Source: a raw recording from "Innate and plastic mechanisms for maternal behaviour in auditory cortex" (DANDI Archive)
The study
Mouse pups away from the nest emit ultrasonic distress calls, and virgin females can learn to retrieve them while co-housed with a mother and litter. The authors imaged calcium in excitatory or inhibitory neurons of the auditory cortex of female mice during tones, pup calls and morphed calls, asking how much call sensitivity is innate and how pup experience and oxytocin shape it.

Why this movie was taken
It is one of many recordings collected to compare responses before and during co-housing. This one is the baseline of a pup-naive virgin. Pup calls morphed in tempo (changed interval between syllables) were played; the sound times are not stored. One grey panel shows in vivo two-photon imaging of a calcium indicator (type not recorded) in excitatory neurons; a cell brightens as calcium rises with firing. The clip is raw frames 141-374 of 1220, at about 3.9 frames per second (0.26 s apart), 0 to 59.14 s. Each frame is a running mean of 3 (0.8 s), lightly smoothed, with fixed contrast (gamma 0.7) and enlarged 1.5-fold. Motion and bleaching are uncorrected; scale is not recorded; the picture may be rotated or mirrored. The excerpt was not chosen for its content and may be uneventful.

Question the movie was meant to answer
In a pup-naive female, do excitatory cells in auditory cortex change brightness while tempo-morphed pup calls are played, and if so which cells, when and for how long?

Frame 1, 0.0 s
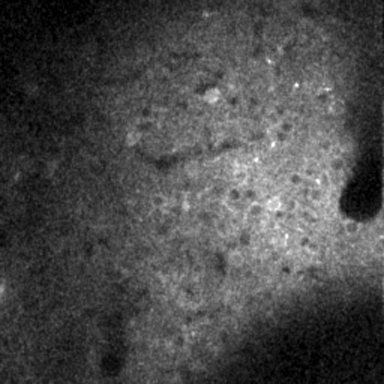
Excitatory neurons of the auditory cortex sit here in a dense mesh of dendrites and axons (neuropil), in a virgin female with no pup experience. Sound reaches these cells mainly through the auditory thalamus and local recurrent synapses, while inhibitory neurons, not the imaged population here, limit how many fire. Each spike opens voltage-gated calcium channels; the indicator binds the incoming calcium and brightens, then fades as pumps and buffers clear it, typically over a fraction of a second to seconds. The experiment asks whether calls with altered syllable intervals drive these cells before maternal experience can retune them.

At this moment the population looks mostly quiet. Many somata are dark discs or faint rings against the neuropil, as expected when indicator is kept out of the nucleus and cytoplasmic calcium is low; some discs may be unlabelled cells. One soma in the most strongly fluorescent neuropil has a bright ring, and another beside a dark vessel-like gap is bright throughout. Either could be firing, or could simply hold more indicator; a filled nucleus can also mean overexpression. The small bright points are probably processes. The large dark club and dark margin are probably blood vessels absorbing or blocking light, so cells there cannot be judged.

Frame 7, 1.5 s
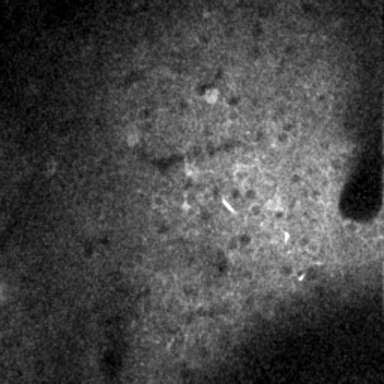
A few excitatory processes and one cell body have probably taken in calcium, without a burst across the population. A short, thick process among the central somata appears by 0.3 s, is brightest around 0.8-1.5 s and is only slightly dimmer at 1.5 s. A curved process and two short segments near the dark margin also brighten. They light up where they lie while the nearest dark somata hold position, which fits calcium entering active dendrites. By 1.5 s a soma beside the elongated dark gap is also starting to stand out, about a third brighter than at 0.8 s.

A small depth shift may contribute: over the same second other bright points fade, the ringed soma loses its crisp outline and the fine tissue texture changes slightly. The neuropil glow also falls by about 6% from 0.3 s. Diffuse input dying away could do this, but so could movement or a change in excitation.

The bright soma beside the vessel-like gap stays bright with no clear transient, which favours high indicator content over a burst of firing. The ringed soma's fading cannot be read as falling calcium while focus is uncertain.

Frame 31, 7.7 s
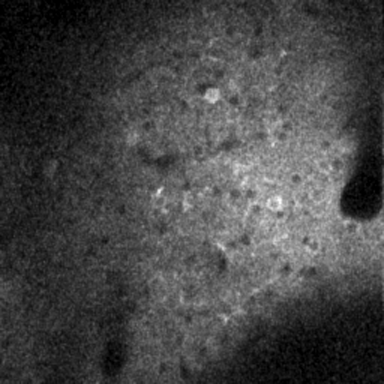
Individual neurons and stretches of process are probably having brief, unsynchronised calcium rises, with no surge among the cell bodies. The clearest is a soma beside the elongated dark gap: it peaks near 2.3 s at about twice the brightness of the surrounding neuropil, dims, rises slightly again at 4.1 s and is close to rest by 5.6-6 s. Two rises, each decaying over a second or two, suit calcium clearance after two short bursts of spikes, while most dark somata nearby stay in place.

The thick central process is faint by 2.6 s and gone by 3.6 s. Other short segments then light up: one to the left of the central somata from 5.6 to 7.4 s, then a curved process and a segment at the dark margin, together, by 7.7 s. The same dark somata remain around them, so local calcium entry in dendrites or axons is the likelier cause, though small focus shifts remain possible.

The neuropil glow swells broadly by about 6% around 6.1 s, then subsides. In other cortex, neuropil signal pools the activity of many axons and dendrites [PMC5519560], so diffuse input may have risen here; movement or excitation changes are not excluded. The ringed soma shows no clear transient. Without sound times, none of this activity can be assigned to calls.

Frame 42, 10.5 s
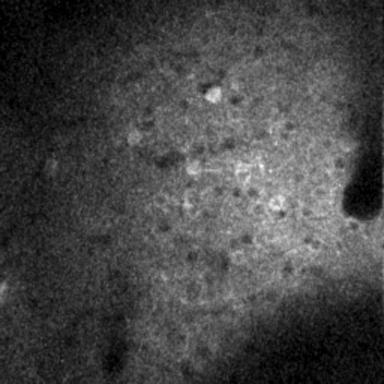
A neuron beside the elongated dark gap has probably just fired a short burst. Its soma, indistinct at 10.0 s, stands out by 10.5 s together with a thin, straight process reaching toward the central neuropil. If that process is its dendrite, spikes propagating back from the soma could have opened calcium channels along it almost at once. This is probably the cell that brightened around 2.3 s, which would make it repeatedly active.

A patch of neuropil and short processes beyond the thin process also sharpens from 10.0 s, perhaps as neighbouring dendrites or a second cell become active. Neighbouring dark somata stay recognisable with only a slight sideways shift, so calcium entry is favoured, though a small focus change could contribute.

The process segments lit at 7.7 s were gone by 8.2 s, fitting brief local events. A structure at the field's left border brightens from about 9.5 s, but drift may have carried it in. Activity remains sparse, with no population-wide rise.

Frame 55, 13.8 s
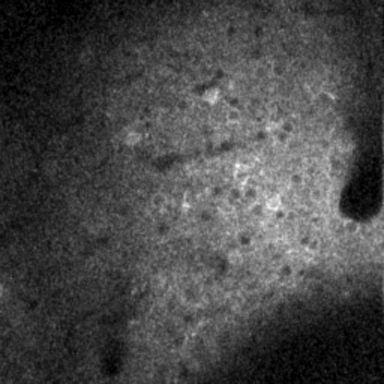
The neuron beside the elongated dark gap is slowly returning to rest. Its soma is brightest at about 10.8 s, falls by 11.5 s, brightens slightly again at 12.0 s and still stands a little above its resting level at 13.8 s. The small second rise suggests a few more spikes rather than one uninterrupted decay. The thin process fades sooner, already weak at 11.0 s. If it is this cell's dendrite, that order makes sense: a thin process has more membrane per volume, so pumps can clear its calcium faster than the soma's.

The angular patch beyond it dims a little but persists to 13.8 s, so it probably belongs to another cell, or to structures with high indicator content, rather than to the same burst.

A few short processes in the dim neuropil light up at 12.3 s and mostly fade within a second. Another appears near the large vessel at 13.8 s, as one beside the lower dark gap starts to brighten; brief local calcium entry or focus shifts could explain them. The ringed soma shows no clear transient. The vessel-side soma softens as the gap beside it changes shape, suggesting movement. No population-wide response is visible.

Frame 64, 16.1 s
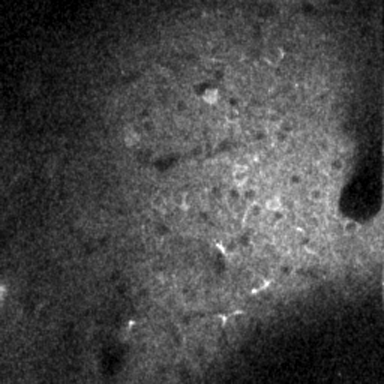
Several dendritic segments have probably taken in calcium together. From 15.6 s, and strongly by 16.1 s, short, thick, partly branched processes light up: one beside a small dark gap below the central somata and two near the dark margin. The first and one of the margin pair flared together before, at 7.7 s, as expected if they belong to one neuron or share input. Dark somata around them mostly hold position and the general tissue texture barely changes, so synchronous calcium entry is favoured over a change of depth, although a slight focus shift may contribute.

A process by the lower dark gap rises abruptly at 14.1 s and stays very bright through 16.1 s. Sustained or repeated activity could hold its calcium up that long. The structure at the left border also brightens from 14.1 s and peaks near 15.6 s, now without sideways drift, so it is probably active too. The short process near the large vessel is weak at 14.8 s, back at 15.4 s and gone by 16.1 s.

The neuropil glow lies several percent higher at 14.1 and 15.4 s than around 12 s, perhaps from diffuse input. The vessel-side soma stays bright, the ringed soma shows no clear transient, and cell bodies show no population-wide rise.

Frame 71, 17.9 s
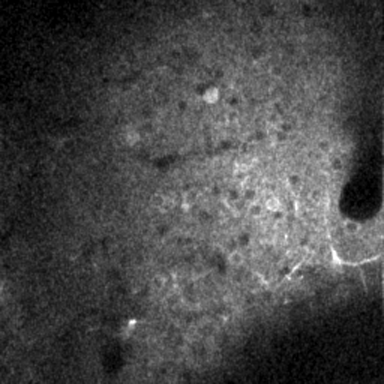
A branched dendrite has probably taken in calcium along all its visible arms at once. Beneath the large vessel, a thickened node and the thin processes running from it, one up beside the vessel and one off to the side, are absent at 16.9 s, faint by 17.4 s and much brighter by 17.9 s, when a third, weaker arm also shows. The node may be a dendritic branch point or a small soma. Back-propagating spikes or a dendritic calcium spike could fill connected branches this quickly; averaging over 0.8 s hides any order of spread.

Most neighbouring dark somata stay in place. The processes lit at 16.1 s fade where they lie, one nearly gone by 17.4 s and the margin pair more slowly, as others appear near the dark margin; that suits staggered dendritic events. A short process above the lower dark gap also flares, brightest near 16.9 s and back near rest by 17.9 s, while the process beside that gap stays very bright. A slight focus change may contribute. The vessel-side soma stays bright, and no population-wide rise accompanies the event.

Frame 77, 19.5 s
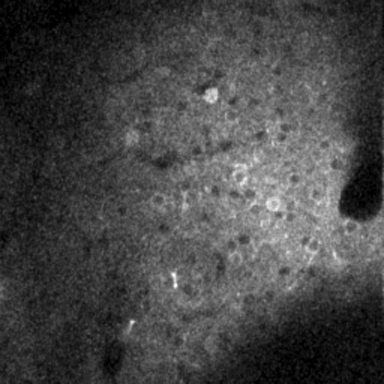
The branched dendrite beneath the large vessel is clearing its calcium. Its node and side arm are brightest at about 17.9-18.2 s; the side arm is nearly gone by 18.9 s, and only a stub of the node is left at 19.5 s. The arm finishes first, as expected if a thin branch, with more membrane for its volume, pumps calcium out faster than the thicker node.

Several somata also look crisper, as cytoplasmic rings around dark nuclei, by 19.5 s, among them the original ringed soma, one in the neuropil above it and one near the dark margin. A small gain in focus on the plane of the cell bodies could sharpen them and hasten the dendrite's loss, but the wider tissue texture barely changes, so a large depth shift is unlikely. The lit stretch of an oblique process beside the margin soma moves nearer to it by 18.7 s; the plane may cut along a slanting dendrite, or another stretch may have become active.

The short process above the lower dark gap, dim at 18.2 s, relights from 18.9 s and is brighter at 19.5 s, so it flares repeatedly. The process beside that gap stays bright, the vessel-side soma is steady, and no population-wide calcium rise is evident.

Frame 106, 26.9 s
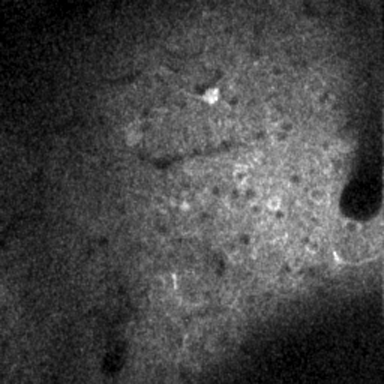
Two excitatory neurons have probably fired short bursts one after the other. In the dim neuropil beyond the elongated dark gap, a soma-sized patch is absent at 20.5 s, visible by 20.7 s, brightest around 21.2 s and nearly gone by 24.3 s. That fast rise and slow fall suit calcium entry and clearance. The soma beside the gap then brightens, modestly at 21.5 s and most strongly at 22.8 s with a thick process at its side, and is back at rest by about 25 s. Several points near it flare around 23.0 s and could be its dendrites.

The short process above the lower dark gap nearly vanishes at 20.7 s, then stays bright from 22.0 to 25.6 s, which suggests repeated local activity. The long-lit process beside that gap flares once more near 21.2 s and fades by about 25 s.

By 26.9 s the dendrite beneath the large vessel lights up again at its node and along a curved arm, while the vessel-side soma brightens and shows a thin process. The same arms filling again and a soma brightening with its own process favour calcium entry over a depth shift; the tissue texture is steady. Activity stays sparse, with no population-wide rise.

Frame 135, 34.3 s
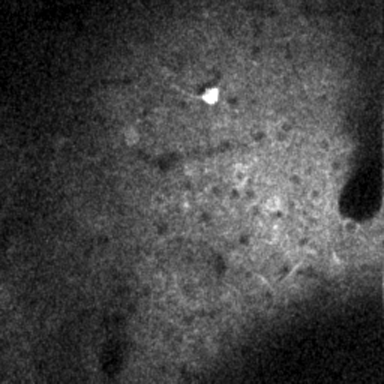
The excitatory neuron beside the small vessel-like gap has probably fired a strong burst. Its soma dims gradually from 27.1 to 33.0 s, then jumps at 33.5 s and by 33.8-34.3 s is far brighter than before (clipped by the display), with its thin process lit as well. Back-propagating spikes would load soma and dendrite with calcium together. The central rings only soften slightly and many dark somata stay recognisable, so focus alone is a weak explanation. My early view that high indicator content explained this cell was incomplete: it probably also has activity-dependent calcium rises.

The soma beside the elongated gap has another short rise, brightest at 27.6 s and over by 28.7 s, as the short process above the lower dark gap flares again at 28.7 s. The dendrite beneath the large vessel is dark from about 28.7 to 31.2 s, relights along several arms at 31.7-32.5 s, and is reduced to a faint stub by 34.3 s. It is bright while the vessel-side soma is dim, so the two are not simply following one shared depth shift.

Two oblique processes near the dark margin light up with the vessel-side burst, from 33.5 s, and are already fading at 34.3 s. They lie where a similar pair lit at 17.9 and 20.2 s, so repeated activity is likely. Activity stays sparse, without a population-wide rise, and no event can be tied to a call.

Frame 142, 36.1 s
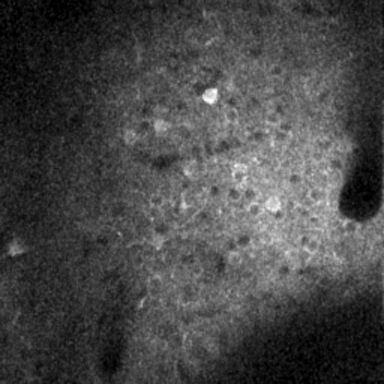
Several excitatory neurons have probably fired within about a second while the vessel-side neuron recovers from its burst. From 35.3 s the leftmost central cell shows a faint soma with a long, thin oblique process and shorter arms, weakening by 36.1 s, as expected when spikes fill a cell and its dendrites. A tapered cell body near the left border rises abruptly at 35.6 s and is more than twice its earlier brightness by 36.1 s. A soma between the elongated gap and the vessel-side cell climbs from 35.6 s and is still bright at 36.1 s. The soma beside the elongated gap is also brighter than at rest, with a weak peak near 35.1 s.

The vessel-side neuron's thin process is almost gone by 34.8 s while its soma dims more slowly, which fits faster calcium clearance from thin processes. Bright points among the central somata are strongest at 34.8-35.3 s and mostly fade by 36.1 s; they could be dendrites cut in cross-section, active or briefly in focus. The oblique processes near the dark margin fade by 35.3 s.

The neuropil glow lies about 4% above its level at 34.3 s, and some rings look crisper. A small depth shift may contribute, but the tissue texture is otherwise stable, so it does not explain the separate cell bodies lighting up.

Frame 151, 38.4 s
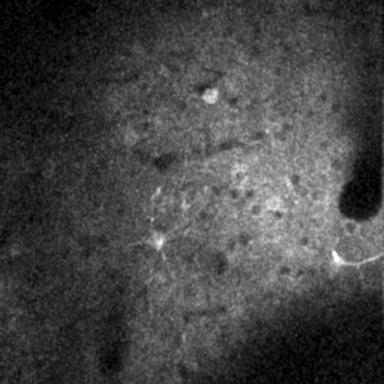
The excitatory neuron among the leftmost central somata has probably fired again, loading its soma and radiating dendrites with calcium. Only a faint patch at 36.1 s, the cell shows its soma and the same long oblique process as at 35.6 s by 37.4 s, then is brightest with several arms around 37.9-38.1 s. The radiating arms could be basal dendrites of a pyramidal cell, filled by back-propagating spikes. By 38.4 s the long process has nearly gone while the soma stays bright, again fitting faster clearance from thin dendrites. Nearby dark somata remain recognisable, favouring calcium entry, though the fading arms coincide with softer rings, so defocus may contribute. A short process above lights earlier, by 36.9 s; whether it belongs to this cell is unclear.

The soma above the elongated gap peaks around 36.6 s and is back near rest by 37.9 s, while the left-border cell fades more slowly. Fast rise and slower fall support brief firing in both.

The dendrite beneath the large vessel relights abruptly at 38.4 s, at its node and along a curved arm, as the first cell fades. The vessel-side soma keeps dimming slowly. Activity is sparse and staggered, without a population-wide rise.

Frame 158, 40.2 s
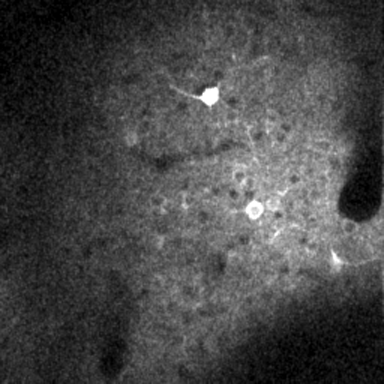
Two excitatory neurons have almost certainly fired bursts nearly together. Beside the original ringed soma, a cell that was only a dark disc with a faint rim through 39.7 s lights up as a sharp cytoplasmic ring at 39.9 s and is much brighter by 40.2 s, its nucleus still dimmer. So at least one dark disc was a labelled, quiet neuron with indicator largely kept out of its nucleus. The vessel-side soma also starts to rise at 39.9 s and is intensely bright by 40.2 s, its thin process filled again. The ringed soma and dark discs next to the new cell barely change, so focus cannot explain this well. Short processes around it also brighten and could be its dendrites.

Shared input, possibly sound-driven, or chance could align the two bursts. Meanwhile, the leftmost central neuron fades to a faint patch by 40.2 s. Beneath the large vessel, the curved arm dims more than its node from 39.4 s, consistent with faster clearance in thin branches. Most neurons stay quiet.

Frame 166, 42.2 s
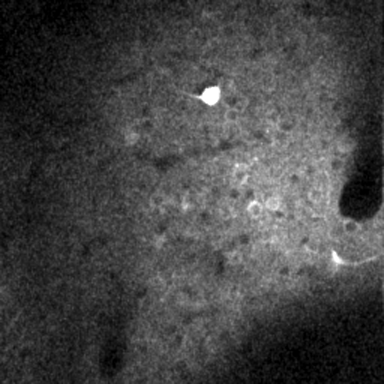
The two neurons that fired together are now recovering at different rates. The newly active ring cell is brightest from about 40.5 to 41.2 s, when its nucleus is almost hidden in the glow. It then fades steadily to a thin cytoplasmic ring by 42.2 s, still brighter than before its burst, while the original ringed soma beside it hardly changes, favouring calcium clearance over defocus. A short process at its side is lost by 42.0 s, before the soma settles. The segments around it vanish by 41.0-41.2 s, so they could be its dendrites or other brief local events.

The vessel-side soma stays clipped throughout, so its exact decay cannot be read, but the glow around it is already shrinking after 41.2 s; a larger or longer burst, or more indicator, would keep it bright. Its long process shortens only after 41.5 s.

Beneath the large vessel, the curved arm strengthens again after a low at 40.5 s and the node brightens with it by 41.7 s, so this dendrite has probably taken in more calcium. Near the large vessel, a quiet cell's cytoplasmic ring starts to brighten from 41.5 s. No population-wide rise follows the paired bursts.

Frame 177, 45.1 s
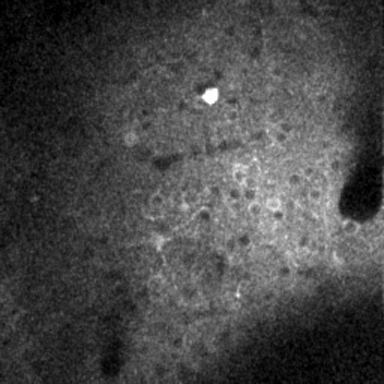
A quiet excitatory neuron near the large vessel probably had a small calcium rise. Its cytoplasmic ring, weak at 42.2 s, is bright at 42.5-43.3 s and fades by 44.0 s to a dark disc with a faint rim. The neighbouring discs do not brighten with it, which favours brief firing over focus.

The earlier bursts are still clearing. The recently active ring cell dims back to its resting level by about 44.0 s. The vessel-side cell's process shrinks to a stub by 43.3 s and is gone by 45.1 s while its soma stays clipped, though less extensively. Beneath the large vessel, the curved arm fades by about 43.5-44.0 s and the node follows, thin branch before thick as in its earlier decays.

At 45.1 s the leftmost central neuron shows several radiating arms that were absent at 44.5 s. They follow the same paths as at 37.9 s, and the soma rises with them, so this is most likely another burst of the same cell. A beaded process near the dark margin lights up in the same half second, and the neuropil glow rises by about 5% over its level at 43.8 s, so these cells may share a wave of input. A slight depth shift could add to the crispness of the dark somata. No population-wide rise of cell bodies is evident.

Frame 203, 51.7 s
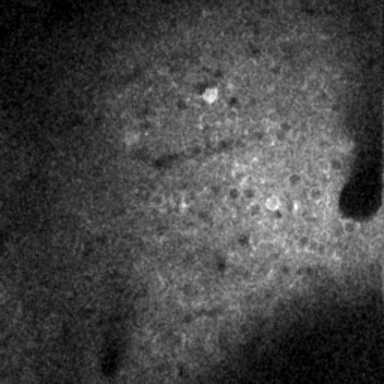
The vessel-side neuron is clearing the calcium from its burst, with at least one renewed rise on the way. Its glow shrinks steadily and the soma is no longer clipped at 48.6 s, but it brightens again at 49.2-50.2 s before falling well below that by 51.7 s, with no process lit. The same cell recovered within about four seconds after its burst near 33.8 s, so repeated firing on top of a large calcium load explains the longer recovery better than a fixed slow clearance.

The leftmost central neuron loses its radiating arms by about 46.1 s and its soma fades by 47.4 s. That suits clearance from thin dendrites first, but the rings nearby soften too, so defocus may contribute.

The process near the dark margin flares strongly, brightest around 45.8 s, and is almost gone by 47.4 s, reappearing only faintly at 49.4 s. It brightens far more than its surroundings, which makes brief local calcium entry likely. The node beneath the large vessel has a small rise at 51.5 s, when a short segment beside the original ringed soma also appears; both remain ambiguous. Most cells stay quiet, and no population-wide response appears.

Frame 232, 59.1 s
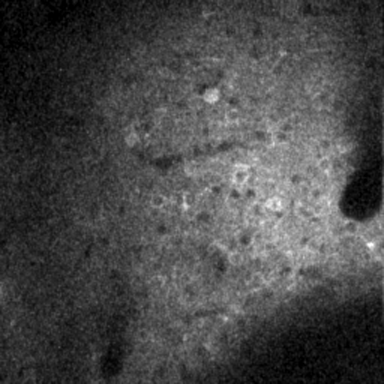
The neuron beside the elongated gap has probably fired again, and several excitatory processes have taken in calcium just after it. Its soma and a thin process brighten from 53.0 s, are strongest at about 53.3-53.5 s and fade by 55.0 s. From 53.3-53.5 s short segments flare beside a paler soma at the end of that gap, below the central somata and near the dark margin. They peak around 54.0-55.0 s, shrink in place and are nearly gone by 56.6 s. They far outshine their surroundings, while most dark somata hold position and the tissue texture is nearly unchanged, so calcium entry is the likelier cause. They could be branches of one neuron or dendrites of several cells sharing input. They lie at different places from the processes that lit together near 16.1 s. The neuropil glow also rises by about 6% at 53.3 s, which fits a brief wave of diffuse input but could include movement.

The vessel-side soma is back near its starting brightness by about 53 s and then stays level, so its recovery is complete. At 59.1 s a bright point appears beneath the large vessel, away from the earlier node, and may be another structure.

The clip therefore ends with sparse, repeated activity in a few cells and processes, no population-wide rise among cell bodies, and nothing attributable to calls without sound times.

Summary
Excitatory neurons of auditory cortex receive sound through the thalamus and recurrent synapses, and inhibition usually keeps their firing sparse. Spikes open calcium channels, so soma and dendrites brighten, then fade as calcium is cleared. Here most cells stayed quiet, while a few neurons and processes flared repeatedly. A cell beside the elongated gap probably fired near 2.3, 10.8, 22.8, 27.6 and 53.5 s. A branched structure beneath the large vessel lit at 17.9, 26.9, 32 and 38.4 s, staying bright to about 44 s. The vessel-side neuron brightened modestly at 26.9 s and strongly at 33.5 s. A leftmost central neuron filled the same dendrites at 35.6, 37.9 and 45.3 s. Three other somata rose once each, at 21.2 s and, two of them, near 36 s. At 39.9-40.2 s the vessel-side neuron and a formerly dark ring cell fired almost together; the ring cell was back at rest about three seconds after its brightest phase, the vessel-side cell only by 53 s, with a renewed rise at 49-50 s. Several processes flared together at 16.1 and 54.3 s. Small depth shifts may have modified some dendritic changes but explain few of them.

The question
The movie answers partly. Some excitatory cells in this pup-naive female do change brightness. The best evidence is the pair at 40.2 s: the ring cell is a dark disc through 39.7 s, bright at 40.2 s, a thin ring again by 42.2 s and at rest by 44 s, while adjacent cells barely change. The vessel-side soma, moderate at 0.0 and 13.8 s, is intense at 34.3 and 40.2 s and near its starting level at 59.1 s. Other rises last about one to several seconds; the gap, leftmost and vessel-side cells also flare, with the same processes, in another baseline recording of this mouse and field, so they are real active neurons. Cell bodies never rose as a population. The neuropil glow swelled by several percent at times (6.1, 15.4, 45.3 and 53.3 s, for example), which could be diffuse input, movement or excitation change. Without sound times, the movie cannot show whether calls or their tempo drove any event; spontaneous firing explains them equally well.

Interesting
First, the vessel-side neuron recovers more slowly than the ring cell after 40.2 s, yet it recovered in about four seconds after 33.8 s, and about as fast after one burst in the other recording. Repeated firing therefore explains the long glow better than fixed slow clearance, though its filled nucleus suggests high indicator content as well. I am fairly confident of the difference, less so of its cause. Unclipped raw traces and targeted electrical recording would separate these.

Second, the ring cell and vessel-side cell began to rise in the same 0.26 s frame, within a 0.8 s average. In the other recording they rose together again, within about half a second, although the vessel-side cell also fires alone. Shared input, perhaps sound, or chance could align them; I have moderate confidence in a link from two coincidences. Correlating both cells across all frames and repeated, timed calls would test it.

Third, dendritic segments flared without an obvious visible parent soma, several together at 54.3 s. Three of these also flared together in the other recording, which suggests one parent neuron or shared input. They could be local dendritic spikes, or branches of active cells outside the plane. I am fairly confident that calcium contributes. Fast multi-plane imaging with a calcium-insensitive red label would separate calcium from focus and trace each branch to its soma.

